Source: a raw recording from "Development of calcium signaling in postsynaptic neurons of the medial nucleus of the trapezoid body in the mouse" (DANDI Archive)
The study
MNTB neurons are glycinergic auditory brainstem relay cells, each driven by a giant glutamatergic synapse, the calyx of Held. The authors image calcium in brainstem slices from mice aged one day to three weeks, spanning hearing onset (about day 12), while giving transmitter receptor agonists or trains of electrical stimuli.

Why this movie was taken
It is one of many recordings made to compare calcium signalling across ages; the same session includes 1 Hz and 100 Hz movies. Here stimulation is at 50 Hz, in a slice filed as postnatal day 7 (a copy is filed as day 14, so age is uncertain); sex is not recorded. Left: widefield GCaMP fluorescence (brighter when calcium rises), fixed contrast, not corrected for bleaching. Right: dF/F against each pixel's running 40 s median after linear detrending, black -8.6%, dark grey none, white +25.9%; slow or sustained changes are suppressed. Paired light and dark edges suggest movement; horizontal bands or uniform shifts may be optical. Motion is uncorrected. The clip shows every second raw frame from 31-223 of 240, about 2 s apart, 0 to 192.8 s, pixels binned 4x4. Stimulus times and spatial scale are not recorded; orientation may be rotated or mirrored.

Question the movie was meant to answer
Does fluorescence in the MNTB change during a recording with 50 Hz stimulation, and if so where, when and for how long?

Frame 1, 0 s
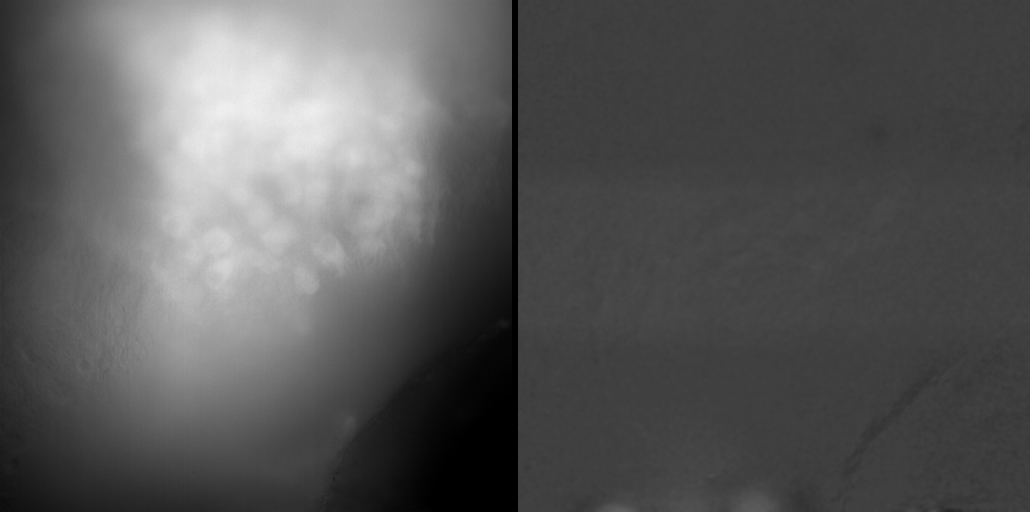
The slice holds a cluster of principal neurons, most likely the MNTB. Each would normally be driven by one calyx of Held, which wraps the soma and releases glutamate onto it. In other work, calyceal glutamate opens AMPA and NMDA receptors, the neuron fires, and calcium enters through NMDA receptors and voltage-gated channels. Metabotropic glutamate receptors can add release from internal stores, while pumps, exchangers and buffers clear the load. During a 50 Hz train, impulses arrive every 20 ms, faster than GCaMP decays, so calcium should summate into one lasting rise. The experiment asks whether the neurons do this at an age probably before hearing onset.

At this moment the neurons appear to be between responses. Their rounded somata crowd together and glow from baseline GCaMP, and several at the cluster's edge have a dimmer centre, consistent with indicator kept out of the nucleus. That glow reflects expression and out-of-focus depth as well as calcium, so it cannot be read as activity. The dF/F is nearly flat across the cluster, although a sustained elevation would be hidden by the running median. Two small patches at the field margin, well away from the cluster, are above baseline; they could be cells active outside it or something drifting there, and one frame cannot decide.

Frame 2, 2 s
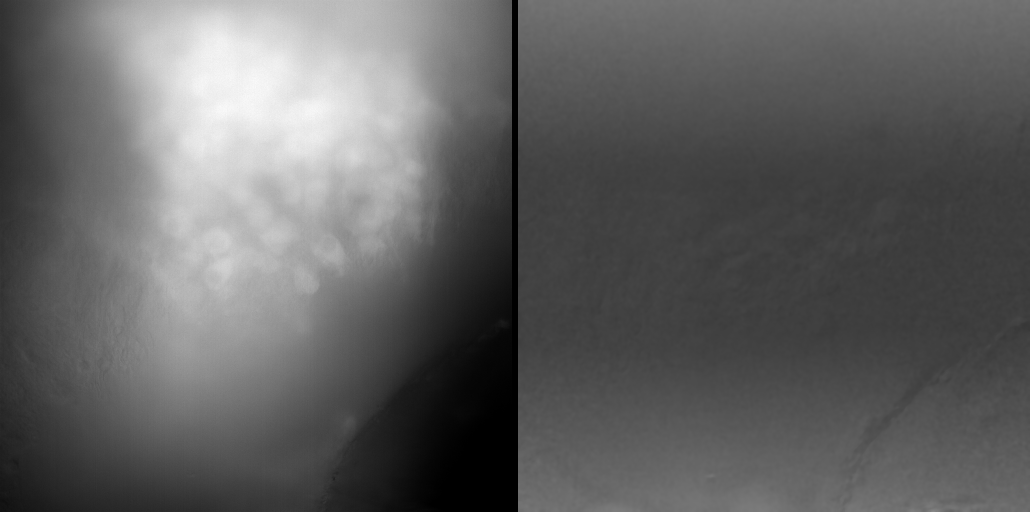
The principal neurons show no calcium response over these 2 s. No soma or group of somata stands out in the dF/F, and the cluster's centre stays near baseline, with only faint mottling. The rise lies in two broad horizontal bands either side of that centre, crossing neuron-rich tissue, surrounding neuropil and the nearly dark corner alike. Calcium entry driven by calyces should follow the outlines of the neurons they contact, so this is most likely a change in illumination or detection rather than synaptic activity.

A 50 Hz train that recruited many calyces should lift GCaMP soma by soma. Either no train has arrived yet, or it recruited too few inputs to show here; without stimulus times the two cannot be separated.

The two marginal patches no longer stand out, though the band now covers that area. They were therefore brief or are now masked, and still cannot be assigned to cells.

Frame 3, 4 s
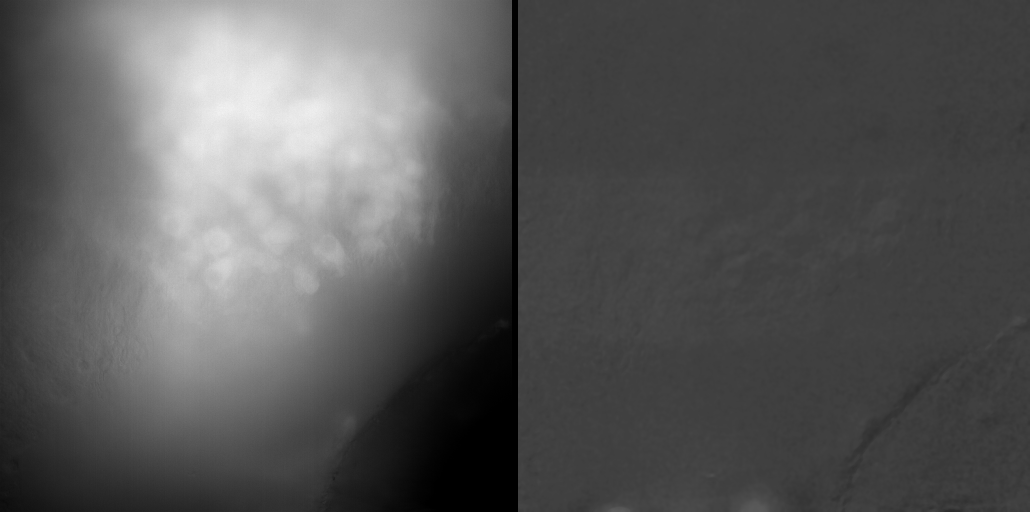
The principal neurons are still between responses, with no calcium transient in any soma I can pick out. The two broad bands have vanished within 2 s, leaving the cluster, its neuropil and the dark corner equally close to baseline. GCaMP can decay that fast, but calcium clearance should follow the neurons rather than end together in cells and nearly dark tissue, so this supports the optical reading.

Faint light and dark relief remains among the somata, and a dark line persists along the oblique tissue boundary. Both fit a slice sitting slightly off its median position, probably through small drift, rather than calcium falling in cells there.

Two small patches again stand out at the field margin, far from the cluster, so the band may have masked them at 2 s. Repeated activity in cells outside the cluster is possible, but drifting material or an edge effect fits too, and neither patch has a clear soma beneath it.

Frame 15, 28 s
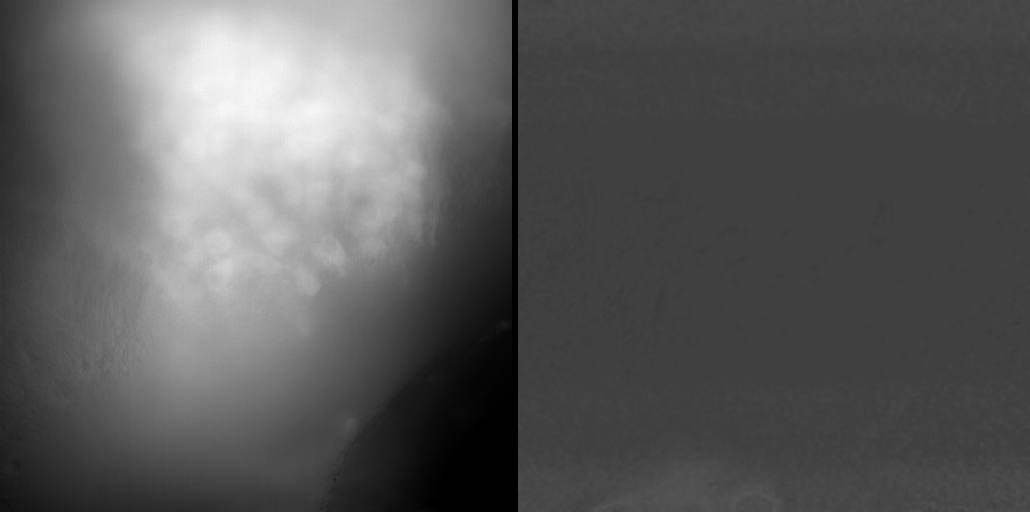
The principal neurons still show no discrete calcium response. No soma or row of somata lights up across these 24 s, as a 50 Hz train recruiting their calyces should make them do. The horizontal bands instead swing above baseline, below it by 20 s, above again at 24 s, below at 26 s and nearly away by 28 s, crossing cells and dark corner alike, so they still look optical.

The upper cluster's GCaMP signal is about 5% brighter at 28 s than at 0 s, but the gain is confined to the zones the bands occupy, including tissue beside the cluster. Between those zones the same cluster is about 1% dimmer. A gradual calcium rise shared by the neurons should not skip the cluster's middle, so this is most likely the bands settling at a brighter level, which the running median absorbs.

The relief among the somata and along the tissue boundary had largely faded by 16 s, consistent with the slice passing near its median position. The marginal patches have become ring-like arcs, which favours out-of-focus material or an edge effect over the active cells I considered earlier.

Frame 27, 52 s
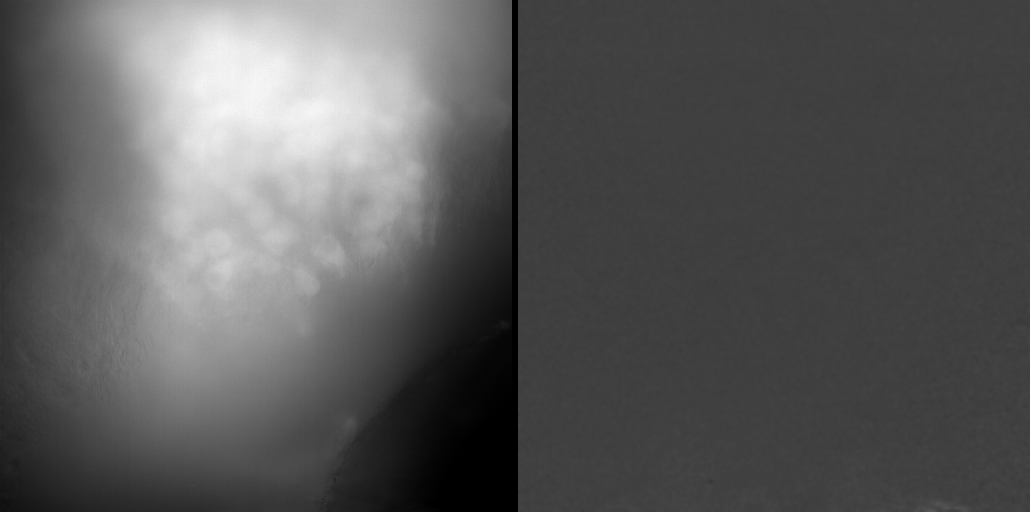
The principal neurons remain quiet at this sampling, with no soma or group of somata rising above baseline in the dF/F through 52 s. The relief among them has gone as well, so the slice is holding steady and a sizeable, lasting calcium transient should be easier to see now than earlier. Probably no train effective enough to recruit many calyces arrived in this interval. A brief response could still have risen and decayed between the frames examined, and a sustained one would be absorbed by the running median.

The cluster's baseline GCaMP creeps up by about 1% to 44 s and drops back by 52 s, in step with neuropil on both sides, which gives no support to a progressive calcium load in these neurons. At 46 s the upper cluster dims for a single frame with the paired bands, again shared by the dark corner, so this still looks optical.

The marginal arcs fade by about 48 s, and a small new patch appears at 52 s at the edge of the dark corner, where no soma is visible. That favours drifting material or an edge effect over active cells.

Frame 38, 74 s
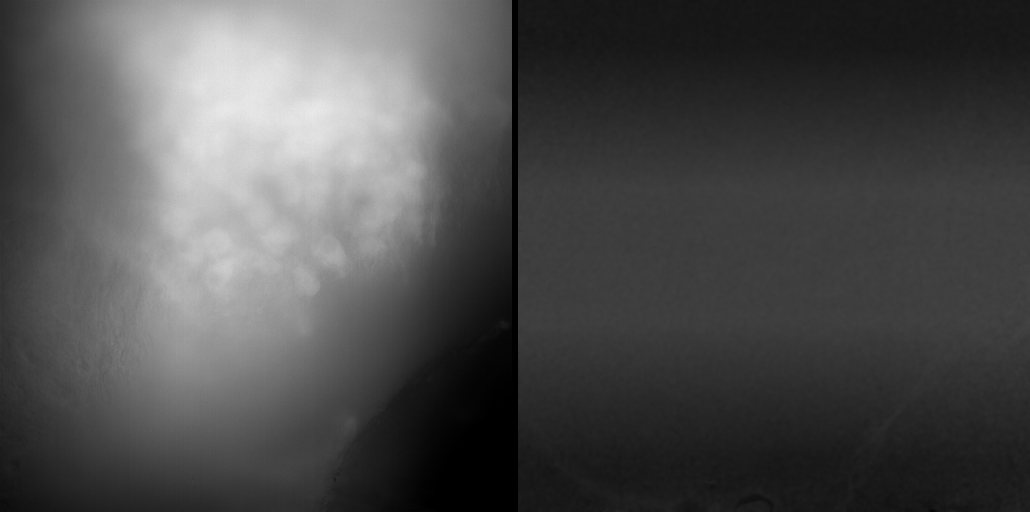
The principal neurons still give no recognisable calcium response through 74 s: no soma brightens in the dF/F, and the middle of the cluster stays near baseline. The upper part of the cluster does dim at 74 s, but within a horizontal band that also crosses the tissue around it, while a second band darkens neuropil and the nearly empty corner. The same pair appeared at 56 s and was gone by 60 s. A real fall in calcium would need neurons holding raised calcium and clearing it together, and could not darken tissue-free regions, so this is again most likely optical.

Between these dips, from 60 to 70 s, the cluster is flat, with no sign of summed calcium from a 50 Hz train. Weak or brief responses between sampled frames remain possible.

The tissue boundary shows a faint dark line at 60 s and a light one at 74 s, suggesting slight drift that barely affects the somata. The marginal patch fades after 60 s and a ring-like outline appears elsewhere along that margin, again favouring drifting material over active cells.

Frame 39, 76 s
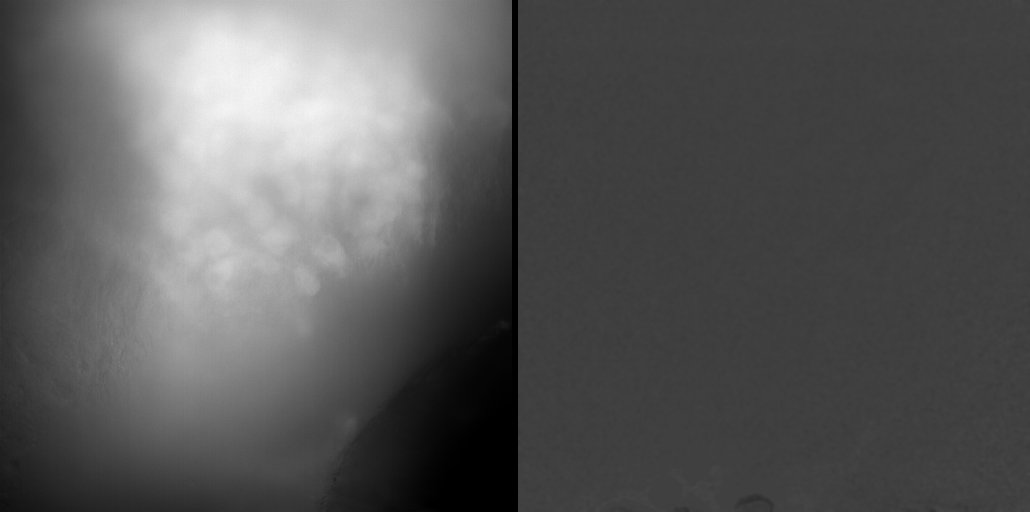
The principal neurons stay between responses: with the bands gone at 76 s, the dF/F is nearly uniform across the cluster and no soma stands above its neighbours. The upper cluster regains its GCaMP brightness within 2 s, but neuropil and the nearly dark corner recover in step, so this is not calcium entering the neurons. A train driving the calyces should raise somata above the tissue between them, and a release of calcium from stores should also be confined to cells. The return to flat supports reading the 74 s dip as optical.

The flat frame also shows no residual elevation such as a strong response in the preceding couple of seconds might leave, although a small, fast transient could already have cleared. The light line on the tissue boundary has faded, so the slice is probably back near its median position. The ring-like outline at the margin persists, still without a recognisable soma.

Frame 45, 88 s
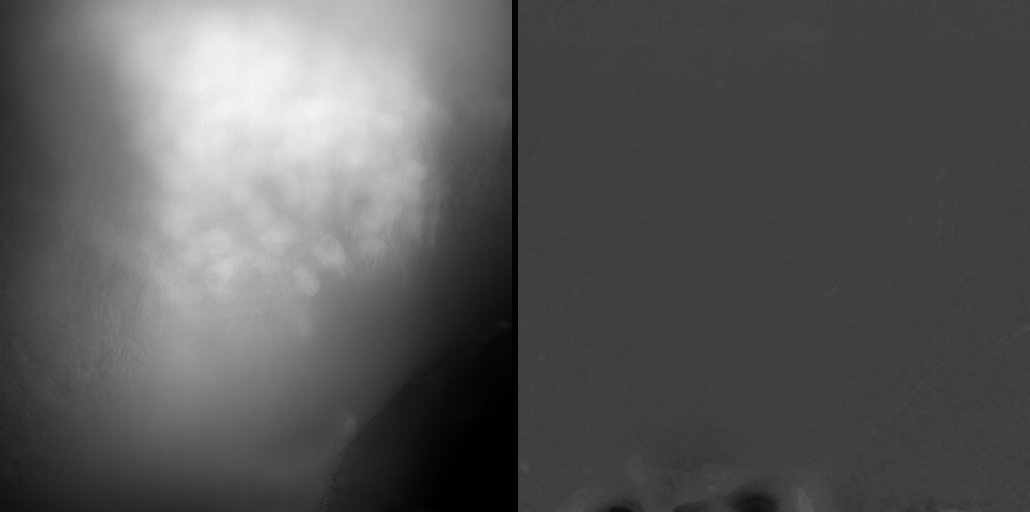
The principal neurons still show no recognisable calcium response through 88 s. The middle of the cluster stays flat in the dF/F, and a barely raised patch in its upper part at 88 s is too faint and diffuse to assign to a soma. If a 50 Hz train was delivered here, it did not load many neurons with calcium strongly enough to be seen at this sampling. The dip at 84 s came as the familiar paired bands and was gone by 86 s, so it again looks optical.

Thin light lines appear by 88 s on the streaks beside the cluster, on the rim of one soma at its edge and faintly along the tissue boundary. Calcium entry should fill a soma rather than trace its border, so the slice is probably shifting slightly again.

The marginal outline has deepened steadily since 78 s into dark patches with light flanks. That favours moving or defocusing material over cells clearing calcium.

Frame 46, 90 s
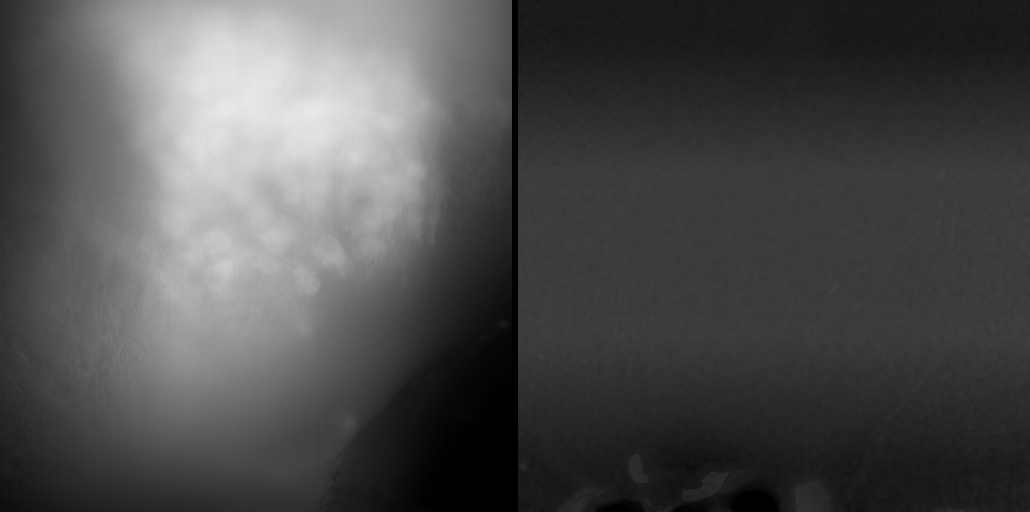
The principal neurons show no sign of a calcium response at 90 s; no soma rises above its neighbours in the dF/F. The upper cluster loses GCaMP brightness within 2 s, but as part of the returning pair of dark bands, which also dim neuropil and the nearly empty corner, while somata in the middle of the cluster barely change. Calcium clearance by pumps and exchangers would act cell by cell and needs a preceding rise, and none was visible at 88 s. This is therefore most likely the same optical dip as at 84 s, though a small synaptic response in the upper cluster could be hidden beneath it.

The thin light rim on one edge soma persists without filling the cell body, so slight displacement still explains it better than calcium entry.

At the margin, sharply outlined patches stay lighter than the darkened band around them. With no somata visible there, they probably reflect drifting material and a locally shifted running median, not cells gaining calcium.

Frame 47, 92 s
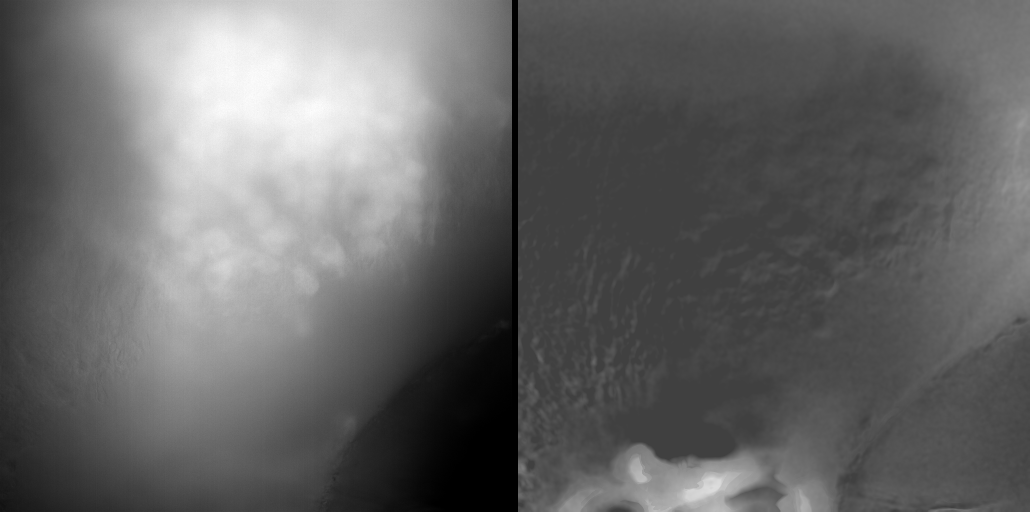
The tissue brightens abruptly at 92 s, probably because the 50 Hz train has now been delivered. In the middle of the cluster, between the bands, GCaMP fluorescence rises about 5% in 2 s, where earlier frame-to-frame changes there stayed near 1% or less. The dF/F looks flat there only because the running median follows the step. Neuropil on one side gains about 4%, and tissue between the cluster and the nearby field edge about 9%. Three companion recordings from other mice, one at 50 Hz and two at 100 Hz, also start to brighten at 90 to 92 s, which supports a timed stimulus.

Summed calcium in calyx-driven neurons would give such a rise, but here the somata gain no more than the tissue around them. Calcium in axons, neuropil and cells below focus could carry much of it. Light scattering may add to it: in rat hippocampal slices, afferent trains evoke optical signals attributed to swelling of neurons and glia (PMC3585794).

Paired edges on somata and streaks show that the slice is also moving, but the cluster has shifted by only a few percent of a soma's width, too little to brighten smooth tissue this much. The marginal patches without visible somata brighten most and are probably optical.

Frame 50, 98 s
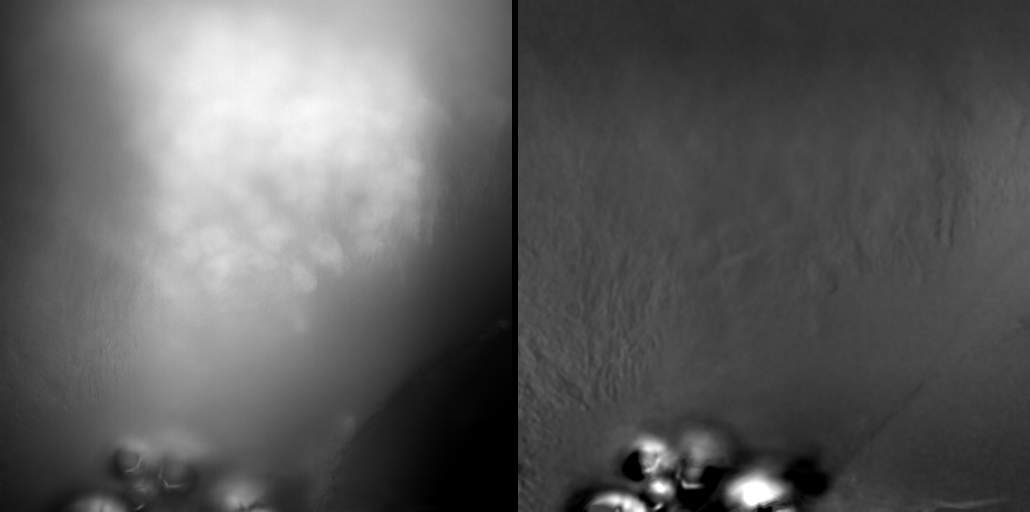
The tissue stays brighter and then starts to decline, as a response to a train would. The middle of the cluster is about 6% above its level before 90 s at 94 s, 7% at 96 s and 5% at 98 s. Tissue between the cluster and the nearby field edge peaks by about 94 s, near 10%, and opposite neuropil peaks at 96 s, near 8%. The dF/F understates all this because the running median has moved up. Yet once displacement is allowed for, somata and the tissue between them gain equally. Calyx-driven calcium should favour the somata, and a few do stand out in a companion recording at 100 Hz. Evoked calcium is therefore plausible but cannot be assigned to principal neurons here.

The slice deforms at the same time. By 96 s the cluster has moved about a fifth of a soma's width and neuropil nearer the margin about twice as far, while the tissue boundary moves much less; all but the boundary have moved partly back by 98 s.

Several rounded bodies with dark rims and curved glints appear at the margin between 94 and 96 s, probably gas bubbles. A similar body appears in a companion recording at the same time, so stimulating current may have produced them, though no electrode is visible. They could push the slice and redirect light, adding to the gain.

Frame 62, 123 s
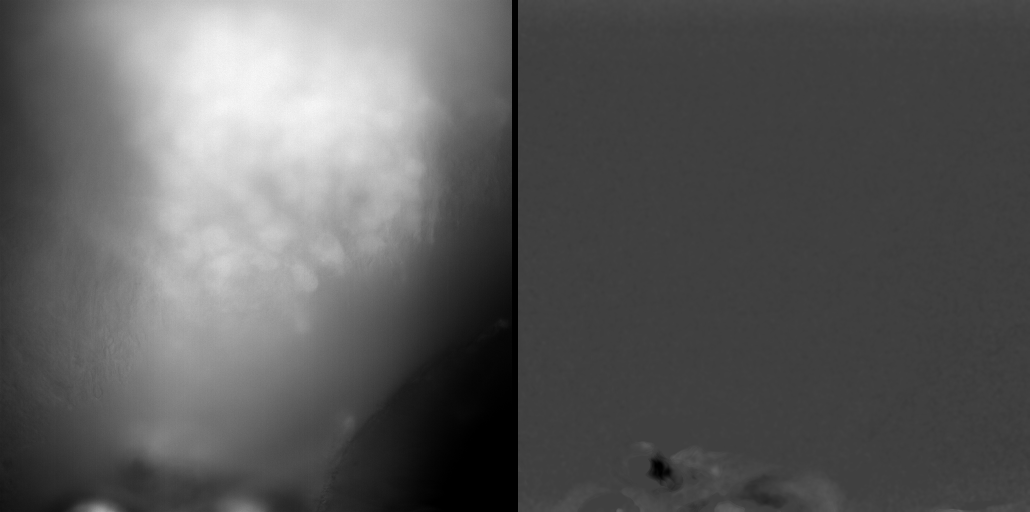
The tissue slowly loses the brightness gained at 92 s, with no second rise in the principal neurons. The middle of the cluster is still about 4% above its earlier level at 100 to 106 s and about 2% above it at 123 s, although the dF/F settles to near uniformity because the running median has absorbed the step. Part of the fall comes as drops of about 1% at 108 and 120 s, which neuropil shares, so these are probably changes in illumination.

Pumps, exchangers and buffers should clear a brief calcium load within seconds, and companion recordings at 50 and 100 Hz lose most of their rise by 100 s. The fast fall to 100 s could be such a clearance, but the long tail fits poorly. The cluster is still displaced by more than a tenth of a soma's width, so a changed focal plane or light path probably holds part of the gain.

The stronger dF/F gain beside the cluster has nearly gone by 102 s, while relief on somata and streaks persists faintly to 106 s. The probable bubbles blur over the same seconds but remain at the margin, nearly neutral in dF/F by 123 s.

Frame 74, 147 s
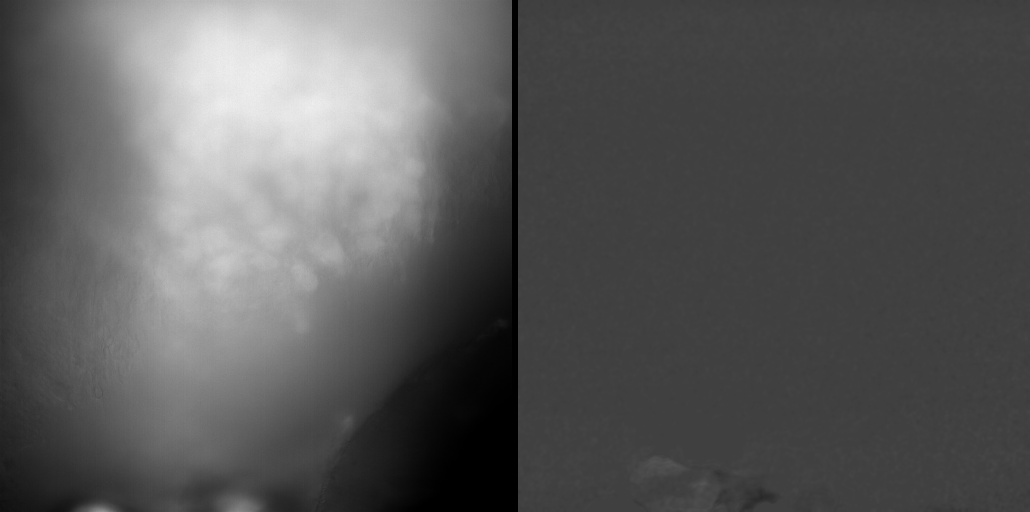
The principal neurons stay without a new response through 147 s, with no soma or group of somata rising in the dF/F. A second train that loaded many neurons with lasting calcium should have interrupted this quiet stretch, so probably none did. A few weakly driven cells, or transients shorter than the gaps between the frames examined, could still be missed.

The cluster's GCaMP signal falls about 3% between 123 and 147 s, passing its level from before 90 s soon after 140 s. Slow calcium clearance after the rise at 92 s could contribute, but the fall continues steadily past that level and is shared by neuropil. Bleaching or a gradual change of focus therefore explains it better, and detrending with the running median hides it. The slice keeps the displacement it acquired, while the tissue boundary creeps slowly without leaving clear relief. The paired dark bands at 139 s are gone by 141 s, again crossing cells and dark corner together.

At the margin, a dark patch turns lighter than baseline by 135 s and then fades, while the shadow over the tissue there clears. A bubble or debris moving off probably uncovered that tissue, rather than cells there taking up calcium.

